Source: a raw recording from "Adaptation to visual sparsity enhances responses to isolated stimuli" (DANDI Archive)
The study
The authors image genetically targeted motion-vision neurons in the optic lobe of living, head-fixed Drosophila viewing light and dark patterns. They ask whether and how responses depend on stimulus sparsity, that is, whether contrast changes are rare and isolated or dense. The optic lobe has repeating columns; neighbouring columns serve neighbouring points of the visual field.

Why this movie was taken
It is one of many recordings, collected to compare ON- and OFF-pathway cell types; it was not chosen for what it shows and may be uneventful. Mi1 neurons (ON-pathway medulla cells) express jGCaMP7b (R19F01 line; brighter = more calcium) in a 2-7-day-old female. One plane. Top: background-subtracted fluorescence. Bottom: change from each pixel's clip median (grey none, white brighter, black dimmer). The clip is one minute (0-59.69 s, 195 frames), starting 1.9 min into a 15 min recording; 4 raw frames are averaged per frame (about 0.31 s, using the stated 13 frames/s; the file also gives a conflicting rate of 3). Smoothed; fixed contrast; no added motion or bleaching correction. Stimulus identity and times, scale and orientation are not recorded. Speckle is photon noise; paired black and white edges may be tissue motion; faint stripes may be stray stimulus light.

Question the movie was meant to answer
Does calcium in Mi1 neurons change during visual stimulation, and if so where, when and in which direction?

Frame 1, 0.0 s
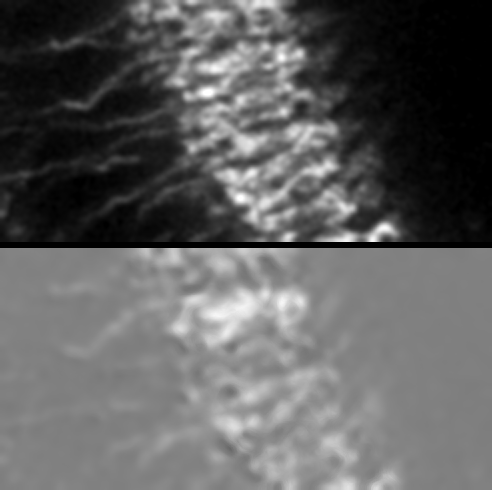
Mi1 neurons carry the ON signal through the medulla, roughly one cell per column, so activity at one place in their array stands for light at one point of the visual field. Work elsewhere shows that L1 is glutamatergic and inhibits Mi1, so brightening, which hyperpolarises L1, lets Mi1 calcium rise; GABA receptors also shape this ON response (PMC6845231). L3 contacts Mi1 too, but it also hyperpolarises to light and is cholinergic (PMC8967382), so it should not simply add drive at a light increment. Mi1 then excites the direction-selective T4 cells, probably with acetylcholine. The dense band is Mi1 arbor in a medulla layer, its roughly parallel strips probably belonging to neighbouring columns. Thin neurites leave one side, probably the axons linking this layer to the cell's other arbors; which layer this is cannot be told here. The experiment asks how calcium in this array follows sparse versus dense contrast changes.

One part of the array stands out. jGCaMP7b is about 36% above its clip median in a patch crossing nearly the whole depth of the band, as expected if one or a few adjacent columns are excited together. The other arbors and the neurites are raised more evenly, by about 10-20%, which could be mild activity or just a brighter baseline or better focus. Local ON stimulation would produce the patch, but without stimulus times spontaneous activity cannot be excluded; its breadth argues against movement alone.

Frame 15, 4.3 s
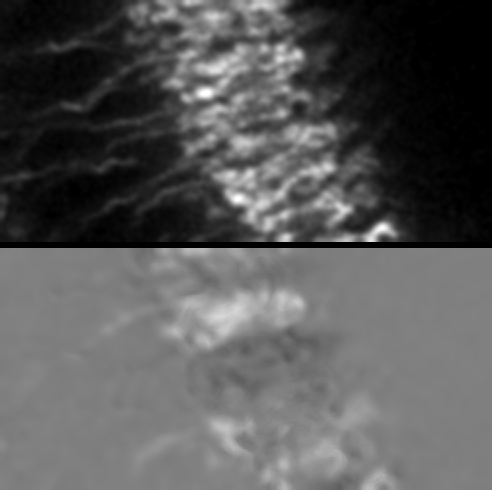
Mi1 calcium keeps a strong difference between neighbouring columns while the whole array dips. The patch spanning the layer's depth stays well above its clip median for all 4.3 s, though its excess falls from about 36% to 21% by the end. jGCaMP7b should fade appreciably over this time after a single brief calcium rise, so these columns probably receive continuing or repeated excitation, or have a raised baseline. The neurite running toward the patch also remains mildly raised, while several others return toward their median.

The adjoining columns start from a much smaller elevation. It fades around 2.5 s, partly returns by 3.7 s, and drops to about 8% below median by 4.3 s, with a boundary following the column strips. That last step is not local, however: patch, adjoining columns, farther arbors and neurites all lose about 10-15% together. Darkening over many columns could do this, through L1's glutamatergic inhibition of Mi1, and so could a small focus change. The boundary therefore marks a standing difference between the columns, not a new divergence. No stimulus record is available to settle the cause.

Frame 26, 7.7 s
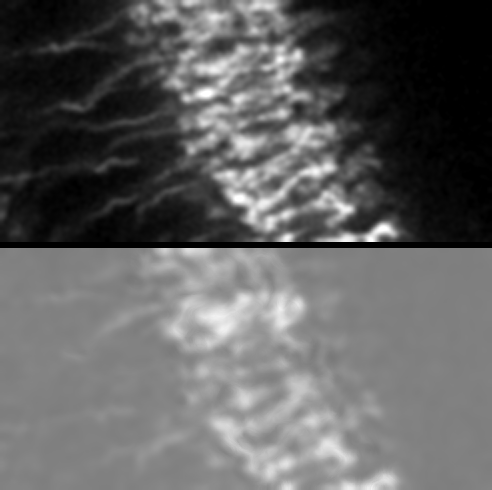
The Mi1 columns that had dropped below their median have recovered, so their dip lasted only a few seconds. They hover near or below it through about 5.5 s, and by 7.7 s jGCaMP7b is mildly above median there and along most of the visible band, with several neurites faintly raised too. Renewed ON drive, or release from L1's glutamatergic inhibition after a dark period, could lift calcium across many columns. However, the tissue moves in between: paired light and dark edges outline arbors and neurites throughout the field, strongest at 6.5 s. Since the broad rise follows this movement and includes the neurites, a small focus change could account for part or all of it.

Arbors at the far end of the band take a different course. They climb to roughly 40-55% above median at about 6.5 s, just when the neurites are dimmest, then fall back to about 20-30% by 7.7 s. A brief local excitation would fit, but the peak coincides with the strongest displacement, so it is uncertain. The patch spanning the layer's depth is firmer evidence. It stays 25-35% above median before, through and after the movement, favouring a raised baseline or repeated excitation over one decaying transient. Whether these columns are visually driven remains unknown.

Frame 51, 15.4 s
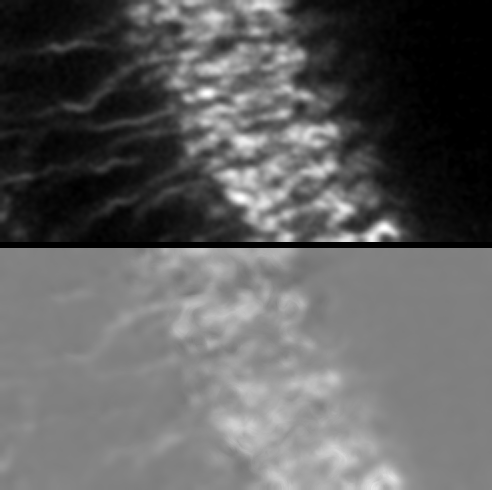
The Mi1 columns that stayed high for about 14 s lose much of their extra calcium just as columns further along the layer gain some. jGCaMP7b in the full-depth patch holds near 30-36% above its median through 14.2 s, then drops to about 18% by 15.4 s. If this is calcium, excitation of these columns has weakened or inhibition has returned, from L1 or from GABAergic cells such as C2 (PMC13211874); a fall within about 1.2 s is plausible for this indicator once drive stops. A permanently raised baseline now looks less likely.

The other columns go the opposite way. Their mild elevation dips at 10.2 and 12.3 s together with the neurites, so those dips may be shared light changes or focus, and it has recovered by 14.2 s. At 15.1 s, within one 0.3 s step, the middle-to-far columns brighten by several percent up to about 20%, most at the far end, and hold this through 15.4 s. Separate inputs to different columns would explain this opposition better than bleaching or a global calcium change. Fine arbor detail softens at 15.1-15.4 s, so a focus shift may alter the sizes, but would not readily lower one group while raising the others. No visual trigger can be assigned.

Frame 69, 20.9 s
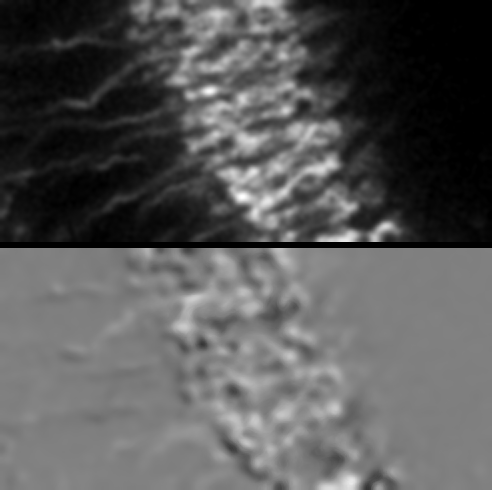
Mi1 calcium subsides along the array, first in the columns that had been high and then more widely. The full-depth patch keeps losing jGCaMP7b signal, reaching its clip median by about 16.3 s; this step overlaps a tissue shift, but the signal only partly returns, to about 15% near 18 s, and is at median again by 19.4 s. Lost ON drive or returning inhibition in these columns would fit.

The rest of the layer stays about 10-15% raised through 19.1 s, when displacement is weak, and sinks to near median between 19.4 and 20.9 s. The far end falls furthest, from about 40% above median at 15.4-16.3 s to below it at 20.9 s.

The decline is uneven. The arbor where the raised neurite joins the layer stays nearly 30% above median, while parts of the patch beside it already fall slightly below median at 19.1 s. Calcium may therefore linger in one cell or column as its neighbours quieten.

The tissue also shifts around 16.0 s, and again by 20.0-20.9 s, putting paired light and dark edges on arbors and neurites. The mottling at 20.9 s is thus mostly displacement, not columns switching on and off. No step can be tied to a stimulus.

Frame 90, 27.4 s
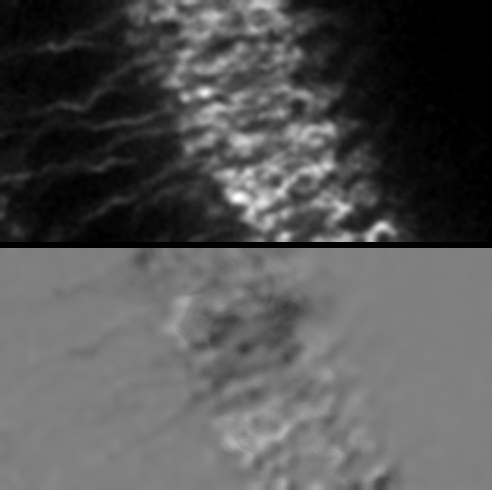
Mi1 calcium is falling locally in the columns that had been high at the start, while columns further along the layer stay mildly raised. Much of a strip crossing the layer's depth is below its clip median at 22.2 s and remains so at 25.2 and 26.5 s, on both sides of the strong tissue movement at 23.1-24.9 s. The adjoining columns sink from about 10% above median to near it over the same time, and the low region edges into them by 27.1 s. Farther columns instead climb between 25.2 and 27.1 s, to about 13-25% above median, so the two parts of the array separate.

Local darkening could lower the first group, since L1 would then release more glutamate and inhibit these Mi1 cells; loss of tonic ON drive or surround inhibition would also fit. The arbor where the neurite joins stays raised beside the dip, perhaps belonging to another cell or column.

The deeper, wider darkening at 27.4 s is weaker evidence. In that single step nearly all columns lose about 8-20%, and the neurites lose about 20%, so focus or a change common to the array adds to it. Much of the array was raised again at 22.2 s after dipping around 21.5 s. No visual trigger can be assigned.

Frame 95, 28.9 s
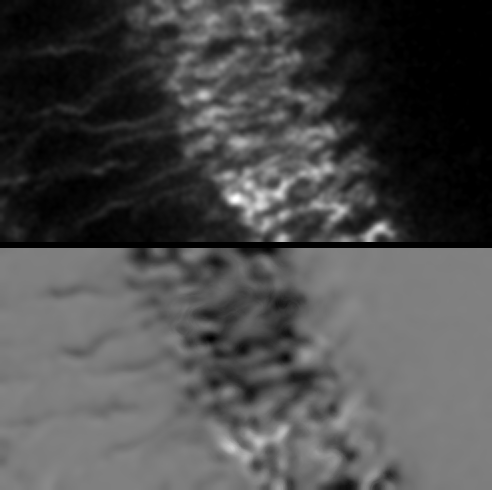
The low-calcium region of the Mi1 array probably spreads to the next columns along the layer. At 28.0 s, when arbors and neurites lie close to their usual position, jGCaMP7b is further below its median in the columns already low at 27.4 s. It has also dropped at two depths of what looks like one neighbouring strip, from about 6% below median at 27.4 s to about 17-20% below it. Columns just beyond stay close to median, so the fall is not uniform along the layer. A fall at both depths within about 0.6 s suits one column's cell losing ON drive or being inhibited by L1. Neurites are also about 20% dim by then, though, so part of the drop may be focus or a fall common to many cells.

The much darker array at 28.6-28.9 s needs the same caution. From 28.3 s fine edges appear throughout, and by 28.9 s the neurites are about a third dimmer and the low columns some 25-30% below median. The columns beyond them still lie within about 5% of median, which a loss of focus across the field would not readily produce. The raised arbor at the neurite junction fades in this phase, along with the neurites, so its loss is ambiguous.

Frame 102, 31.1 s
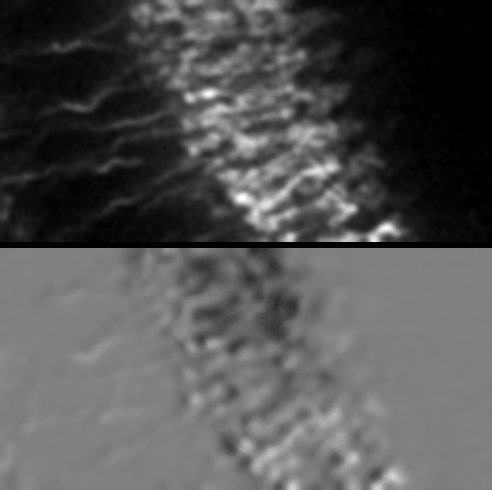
Mi1 calcium recovers in part of the low region, while columns toward one end of the visible band stay below their median. The wide depression persists through 29.5 s. By 30.2 s, jGCaMP7b has returned toward median in the adjoining columns, and arbors beyond them are mildly raised. Most neurites are still dim and displaced then, so refocusing alone does not easily explain this uneven recovery. It also suggests that the earlier broad darkening included a real, brief calcium fall as well as defocus.

At 30.8 s, when displacement edges are weaker, the contrast between low and recovered columns remains. It also survives the tissue shift at 31.1 s, when neurites sharpen and brighten. Thus the low columns probably still lack ON drive or remain inhibited by L1, while their neighbours have regained drive or been released from inhibition. The fine light strands at 31.1 s are largely movement, and no visual trigger can be assigned.

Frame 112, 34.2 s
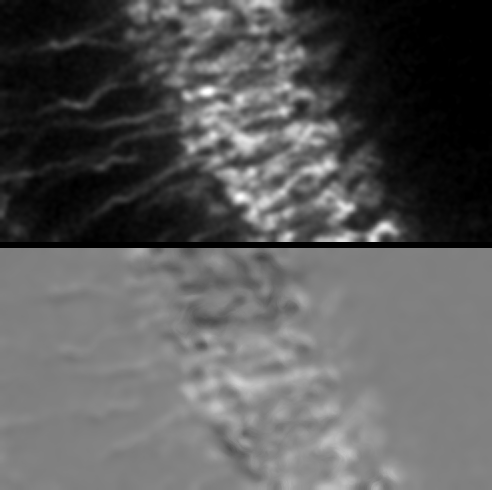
Mi1 calcium probably dips across much of the array, then rises within about 1 s, on top of a lasting difference between columns. The low columns stay below median throughout 31.1-33.5 s, though tissue displacement breaks up the pattern at 31.7-32.6 s. At 33.2 s displacement edges nearly vanish, and jGCaMP7b is below median along almost the whole layer, deepest at two depths within the low group. By 33.5 s the other columns are back near median, and a strip crossing much of the layer's depth is slightly above it; by 34.2 s this strip and its neighbours are clearly raised.

Renewed ON drive, or release from L1's inhibition after darkening, could lift many columns together. The low columns also rise, but only to slightly below median, so they probably share the drive from a lower starting point. Neurites dim at 33.2 s and brighten with displacement edges by 34.2 s, so a focus change may contribute to the shared swing, but less readily to the persistent column difference. No visual trigger can be assigned.

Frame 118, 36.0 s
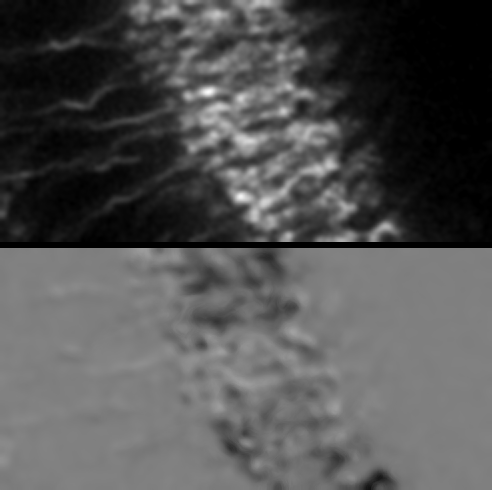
The low Mi1 columns briefly regain calcium and then lose it again, while columns at the opposite end of the visible band fall and a group between them stays active. In the low group, jGCaMP7b climbs from below median at 34.5 s to slightly above it by 35.1 s, then is clearly below again by 35.7 s. The opposite end, raised at 34.2 s, is already lower at 34.5 s and below median by 35.1 s, so the array is not changing in unison.

The pattern at 35.7 s is the firmest, because displacement edges are weak and the neurites sit near their median: two low groups flank a mildly raised one. Separate local inputs, such as ON drive in the middle and L1 inhibition or lost drive on either side, would fit; surround inhibition is another possibility. The low group's fall within 0.6 s is fast for jGCaMP7b, so focus may contribute. Tissue movement probably exaggerates the deeper darkening at 36.0 s, and no visual trigger can be assigned.

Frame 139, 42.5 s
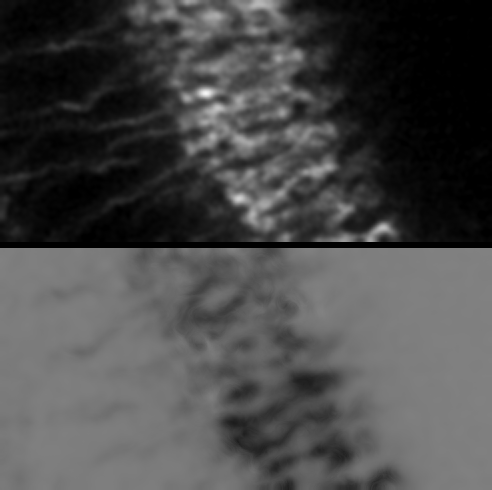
Two groups of Mi1 columns follow partly separate calcium courses, and both also share brief array-wide dips. In one, a strip crossing most of the layer's depth stays 10-28% below its median from 36.0 to 41.2 s, including at 38.2 and 41.2 s when tissue displacement is weak. Its two depths stay low together, as expected if the same column's cells lack ON drive or remain inhibited by L1.

The group on the other side of the middle columns fluctuates more. It falls steeply at 36.9-37.5 s, to about 25% below median, and returns to within about 10% by 38.2 s; neurites and the first strip dip with it, so focus or a common darkening may contribute. It weakens again at 39.4-40.6 s and approaches median at 40.9-41.2 s, when a far-end arbor briefly rises some 13-20% above it.

From 41.2 to 42.2 s the groups diverge: jGCaMP7b in this second group and the strip bordering it falls by about 15-20% while the first strip recovers by about 10%. Local darkening, with renewed L1 inhibition, could explain this. At 42.5 s everything drops a further 10% or so, neurites somewhat more, giving the widest and deepest fall of this interval; that last step may be focus. No visual trigger can be assigned.

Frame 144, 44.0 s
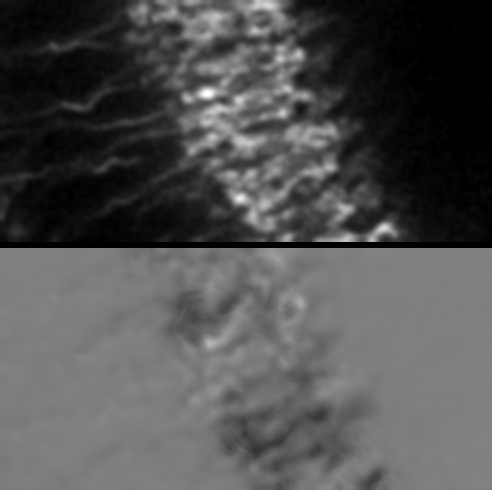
Calcium in the steeply lowered Mi1 group begins to recover after about a second, and the columns do not all recover together. The group is lowest around 42.8 s, about 35% below median, and still about 30% below at 43.4 s, when displacement edges are weak. Neurites dim by up to a third in the same period and are still low at 43.4 s, so focus or a fall common to many cells deepens it. The better evidence comes at 43.7 s: neurites are back at median, yet jGCaMP7b stays 20-30% low in the farther strips. A local calcium fall is therefore probably part of it. The strips next to the middle columns have by then risen to within about 10% of median, and the farther ones remain low at 44.0 s. ON drive or release from L1's inhibition reaching some columns before others would fit.

The strip on the other side of the middle columns sinks by 43.1 s to nearly 30% below median, then rises to about 11% below by 43.7-44.0 s. Both groups are low together at 43.1-43.4 s while the middle columns are only about 10% down, which again suggests separate local inputs or surround inhibition. The light streak beside the strip at 44.0 s may be displacement. No visual trigger can be assigned.

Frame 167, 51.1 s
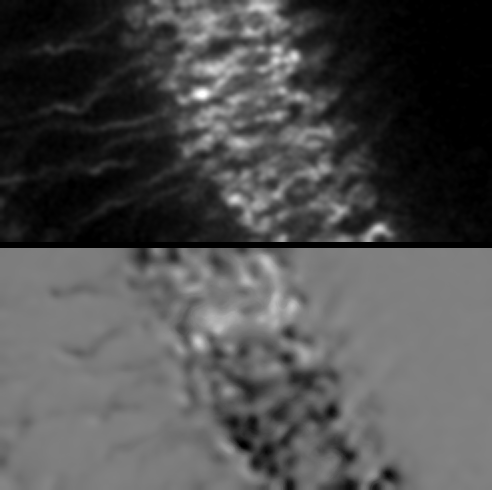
One Mi1 column becomes briefly active in the middle of this interval. Two patches at different depths of what looks like one strip lift slightly at 45.2-45.5 s, then jump at 47.7-48.0 s to roughly 25-30% above median, and are back near median by 48.6 s. Neurites and the strips on either side are dimmer at that moment, so refocusing does not explain it; a short pulse of ON drive, or release from L1's inhibition, to a single column would.

Two other groups then exchange states. The strip that had been low for much of the past 15 s is still about 25% below median at 46.5 s, nears it at 47.1 s, dips again at 47.7 s, and passes above it in short rises near 49.5 and 50.8-51.1 s. This fits drive reaching one or a few columns again. The group beyond the middle columns reaches near median at 47.1 s and then sinks, to about 27% below by 51.1 s, with the low region spreading toward the middle columns.

The tissue is displaced from about 47.7 s, so the mottling is partly movement, and the neurites fade by about 30% by 51.1 s. The sinking group could therefore be dimming with focus as well as losing calcium. The rising strip runs against that trend and is the firmer change. No visual trigger can be assigned.

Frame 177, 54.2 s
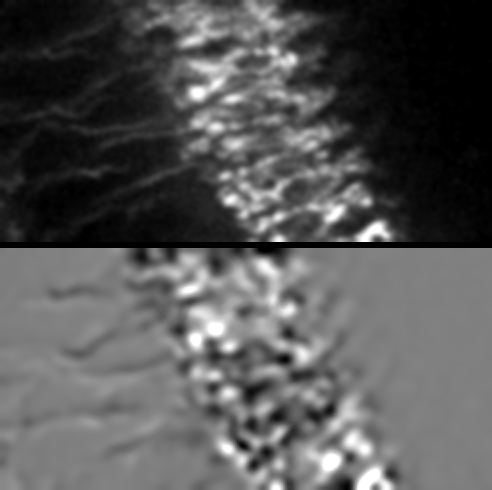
Calcium probably rises across most of the visible Mi1 array at the end of this interval, after a period in which one strip held up while the columns beyond it sank. The strip stays near or slightly above its median through 53.5 s. The low group deepens to about 40% below median by 52-53 s, as continued loss of ON drive or L1 inhibition could cause, but the neurites fade by as much, to 45% below median, so defocus probably accounts for part of it. The strip's persistence against that fading is the better sign of calcium.

The far end of the band leads the recovery. Arbors there, on the side away from the neurites, begin to climb by 53.2 s and pass median at 53.5 s, while the adjoining columns are still deeply low and the neurites at their dimmest. By 54.2 s jGCaMP7b climbs along the layer: the low columns return most of the way to median, the strip rises to about 20% and the far end to some 35-55% above it. Widespread ON drive, or release from inhibition after darkening, would fit. Tissue displacement peaks at 53.5 s and eases by 54.2 s, and the neurites brighten too, so returning focus contributes to the shared rise but less readily to the far end's early and larger one. No visual trigger can be assigned.

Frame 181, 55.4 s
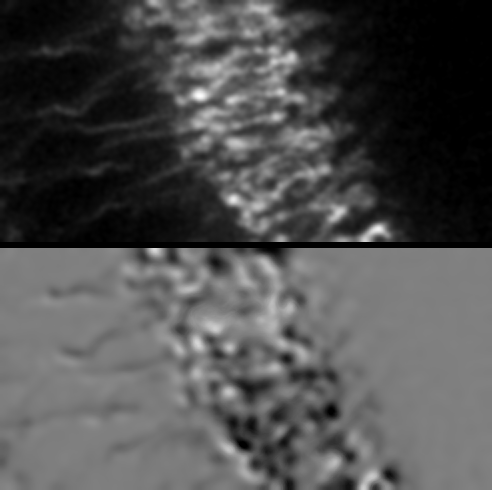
The rise in Mi1 calcium across the array proves brief, and the earlier difference between columns reappears as it ends. The far end peaks first: jGCaMP7b there is already falling at 54.5 s and nears or drops below its median by 55.4 s. The low columns keep recovering and come closest to median around 54.8 s, then sink across much of the layer's depth at 55.1 and 55.4 s. The raised strip dims over the same period but stays mildly above median.

A short pulse of ON drive, ending at different times in different columns, could explain this. L1's inhibition returning to the low columns, with some drive persisting in the strip, would fit the restored contrast. The fall between 54.8 and 55.1 s is fast for jGCaMP7b, and several neurites dim with it, so a focus shift may exaggerate the shared drop. It would not readily explain the far end's earlier decline or the strip remaining raised. No visual trigger can be assigned.

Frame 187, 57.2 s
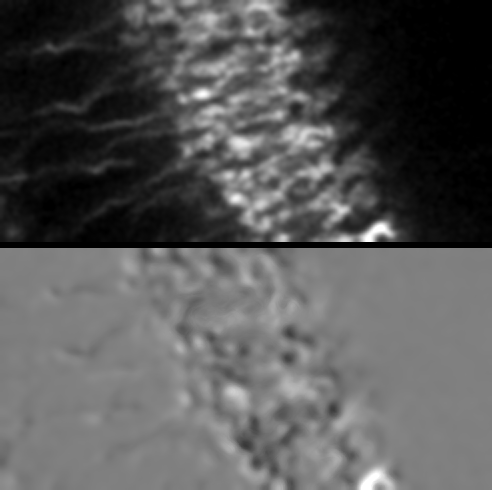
Calcium rebounds in the low Mi1 group, and the column within it that fired briefly at 47.7-48.0 s becomes active again. The low region first deepens and fills in across the layer's depth until 56.0 s, as continued loss of ON drive or L1 inhibition could cause. By 56.3 s jGCaMP7b has climbed most of the way to median, and by 56.6 s the same two patches at different depths of one strip are about 10-15% above it. Both persist through 57.2 s, while strips just beyond stay slightly low, as expected if ON drive is strongest in one column. The patches climb by over 40% between 56.0 and 56.6 s, whereas the neurites brighten by about 15%, so refocusing or a rise common to many cells may explain part of the step but not all.

The formerly raised strip stays close to median throughout and does not share the rebound. A bright arbor at the far end climbs from about 10% below median at 55.7 s to 40% above it by 56.3 s and stays there, though slight displacement may contribute. Local inputs that differ between columns fit best, but no visual trigger can be assigned.

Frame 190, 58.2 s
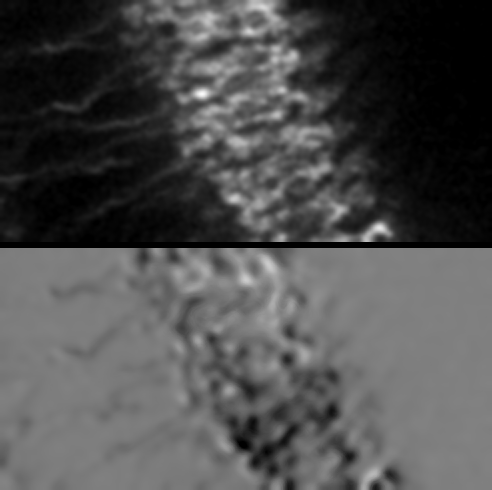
The brief activity in the Mi1 column ends, and the low state returns to the surrounding columns in sequence. Strips just beyond it, toward the far end, lose calcium first, falling clearly below median by 57.5 s while the active strip is only starting to dim. jGCaMP7b in the strip's two patches then fades together over about a second, to about 20% below median by 58.2 s; the small light spot left in the patch nearer the neurites is largely displacement. The bright far-end arbor weakens by 57.5 s, drops to near median by 57.8 s and is slightly below it by 58.2 s.

Lost ON drive, or inhibition from L1 or GABAergic feedback returning at different times in different columns, would fit. Columns at the opposite end stay near median throughout, and the strip beside them slips only slightly, so neither bleaching nor a uniform calcium fall explains the change. The neurites do dim, by over 20%, as the column fades. A focus shift, or a fall shared by many Mi1 cells, may therefore supply much of the drop, and the unequal timing between columns is the firmer evidence for local calcium changes. No visual trigger can be assigned.

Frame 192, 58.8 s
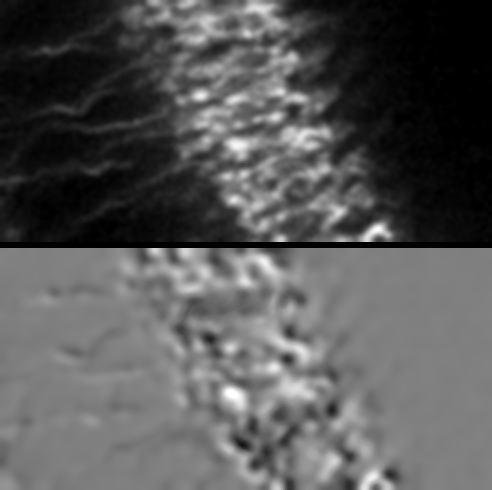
The same Mi1 column that was active at 56.6-57.2 s becomes active again, about 2 s after its last onset; with the burst at 47.7-48.0 s this is its third clear activation. By 58.5 s both patches are climbing but still below median. By 58.8 s jGCaMP7b is about 20-25% above median in both. Two depths of one apparent strip rising together on each occasion supports repeated ON drive to a single column, or repeated release from L1's inhibition, and makes a chance focus change less likely.

The columns just beyond recover only partly, to about 8% below median, and far-end arbors rise modestly, so some of the drive may be shared. Columns at the opposite end rise to about 10% above median, while part of the strip beside them stays at or just below its median, perhaps from local lack of drive or surround inhibition. Neurites sharpen and brighten by about 15% in the same step, with faint paired edges at 58.8 s, so a small tissue or focus shift probably adds to the abrupt rise, which is more than twice as large in the column. No visual trigger can be assigned.

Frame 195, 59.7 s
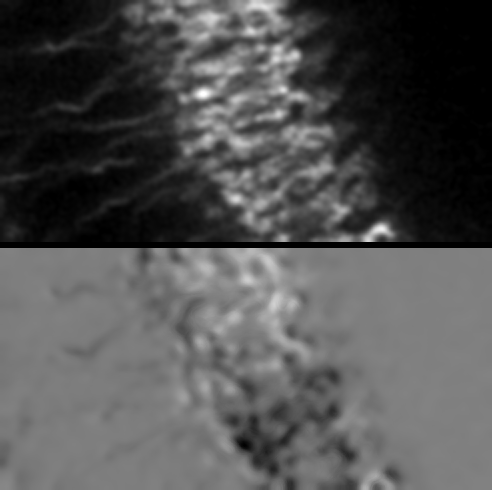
This latest activation of the Mi1 column is brief: its calcium drains over about 0.9 s and the low state returns around it, much as after the previous one. jGCaMP7b falls in both patches by 59.1 s, is slightly below median in both by 59.4 s, and is about 18% below by 59.7 s. The two depths decline nearly in step, as expected if one cell's arbors lose drive together. Columns toward the far end sink again, as lost ON drive or returning inhibition from L1 could cause.

The strip beside the raised opposite end instead moves from near median to about 5% above it by 59.4 s, and that end stays about 10% raised. Paired edges weaken after 58.8 s, so movement probably exaggerated the earlier peak, and the neurites dim by about 12% by 59.7 s, so focus may add to the decline. The opposite trends still favour local calcium changes. Over this minute, Mi1 calcium rises and falls in separate column groups, on top of dips shared by the whole array; whether visual stimulation drives this remains untested without stimulus times.

